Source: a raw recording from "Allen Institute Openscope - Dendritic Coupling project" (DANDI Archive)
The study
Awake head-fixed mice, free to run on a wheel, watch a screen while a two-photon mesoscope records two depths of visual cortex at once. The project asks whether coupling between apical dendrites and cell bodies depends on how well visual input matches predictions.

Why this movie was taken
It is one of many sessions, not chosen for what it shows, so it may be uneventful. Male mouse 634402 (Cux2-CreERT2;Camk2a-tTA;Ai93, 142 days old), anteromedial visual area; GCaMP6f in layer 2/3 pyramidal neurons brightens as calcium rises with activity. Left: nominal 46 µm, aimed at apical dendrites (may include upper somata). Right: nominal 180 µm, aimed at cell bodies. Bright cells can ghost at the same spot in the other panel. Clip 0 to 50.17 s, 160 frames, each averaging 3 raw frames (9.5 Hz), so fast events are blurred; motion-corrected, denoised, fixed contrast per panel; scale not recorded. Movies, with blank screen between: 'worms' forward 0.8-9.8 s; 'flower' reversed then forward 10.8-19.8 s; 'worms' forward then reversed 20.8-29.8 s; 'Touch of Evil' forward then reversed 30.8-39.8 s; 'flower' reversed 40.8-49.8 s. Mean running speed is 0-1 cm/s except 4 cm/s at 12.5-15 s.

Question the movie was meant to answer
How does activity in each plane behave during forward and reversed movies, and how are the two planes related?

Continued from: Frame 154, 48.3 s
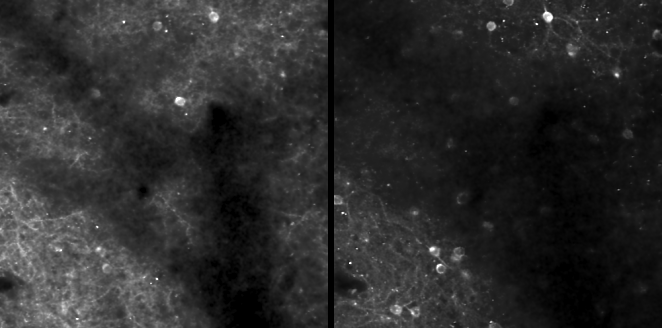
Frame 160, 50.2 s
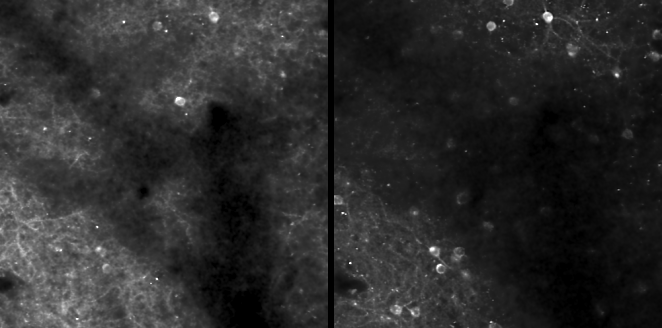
One neuron in the lower deep cluster fires briefly as reversed 'flower' ends, and a second deep cell follows. The soma at the cluster's edge, active also near 33.4, 37.9, 40.1 and 44.5 s, is at rest at 48.9 s, peaks at 49.2 s and is near baseline by 49.9 s, as expected for a short spike burst. Its bouts, two to five seconds apart, span movies and blank intervals, so spontaneous or loosely timed firing is likelier than direction selectivity.

The far-edge deep soma lights up around 49.5 s, peaks at 49.9 s and is still bright at 50.2 s. It rose before the movie's end at 49.8 s, so it is not an offset response, and it has fired repeatedly through the clip.

A small shallow patch near the lower margin, which flared with the ensemble at 46.1 s, brightens alone at 48.9-49.2 s. Its independence suggests that the ensemble's members are only loosely linked.

The upper deep soma dims while its dendrites look clearer, so slight depth drift is probable. The thicker shallow branches hold steady. Across the clip, most somata fired individually, and no shallow signal could be securely traced to a deep soma.

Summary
Layer 2/3 pyramidal neurons combine basal and apical inputs, and GCaMP6f reports the calcium that spikes and dendritic events let in. In this clip, activity was sparse and mostly staggered: single somata brightened and cleared within one to two seconds while neighbours and the shallow mesh stayed steady. Two deep somata fired again and again, one at the lower cluster's edge (for example 5.0, 9.2, 13.3, 29.3, 30.9, 33.4, 40.1, 44.5 and 49.2 s) and one at the far edge (5.4, 10, 40.7, 45 and 49.9 s). The brightest shallow soma dimmed early, then rose again at 13.3 s. During the running period (12.5-15 s) several cells and neurites rose within about a second, at 13.3-14.2 s. Scattered shallow neurites peaked together at 16.1 s, around a surge of an upper deep soma and its dendrites at 16.4 s. A deep neuron was active near 6.0, 15.8, 25.9, 36.0 and 46.1 s, and once more at 47.3 s; a distant set of shallow neurites joined it clearly in four of the five timed events, weakly at 36.0 s and hardly at 47.3 s. Slow depth drift probably altered the finest branches.

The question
Partly for activity in each plane; barely for apical-somatic coupling. The deep plane showed brief bursts in individual somata, and the shallow plane mainly steady mesh with occasional local neurite signals and a few true upper somata. Neither plane showed a population response to onset, offset or reversal. Similar events occurred in forward 'worms' (6.0 s) and reversed 'flower' (46.1 s), so direction was not required, but without repeats a preference cannot be excluded. Most shallow spots that followed deep somata were probably ghosts. The one candidate link between planes, the recurring deep neuron and the shallow neurites, broke down at 36.0 and 47.3 s, when the soma fired strongly and the neurites hardly did. The soma-dendrite rise at 16.4 s lay within the deep plane, and no shallow neurite was traced to a deep soma.

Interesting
First, the deep neuron and shallow neurites recurred about every ten seconds, near five seconds into each movie, whatever its content or direction. In a clip from another mouse's anteromedial area, several deep cells likewise recurred about 2.9 s into different movies; a V1 clip from this mouse's session showed at most one comparable site. This could reflect elapsed-time coding, a shared screen event or an internal rhythm. Confidence is high for recurrence, low for cause. Varying movie length and spacing, and recording in darkness, would separate these.

Second, the scattered neurites rose together near 6.0, 16.1, 26.2 and 46.1 s, but not always with the deep neuron. They may be one branching axon, one tuft or co-active cells. In layer 5 neurons, tuft calcium is dominated by widespread, correlated transients (PMC6974354), which would allow a single tuft. I am fairly sure of the synchrony, unsure of identity. Sparse labelling with volumetric tracing and faster imaging would tell.

Third, several cells in both planes rose within a second during the only run, yet most did not. Running responses in this area are known to differ in sign between neurons (PMC8967903), so selective recruitment is plausible, but one run during one movie cannot prove it. Many runs, with and without a movie, would test it.

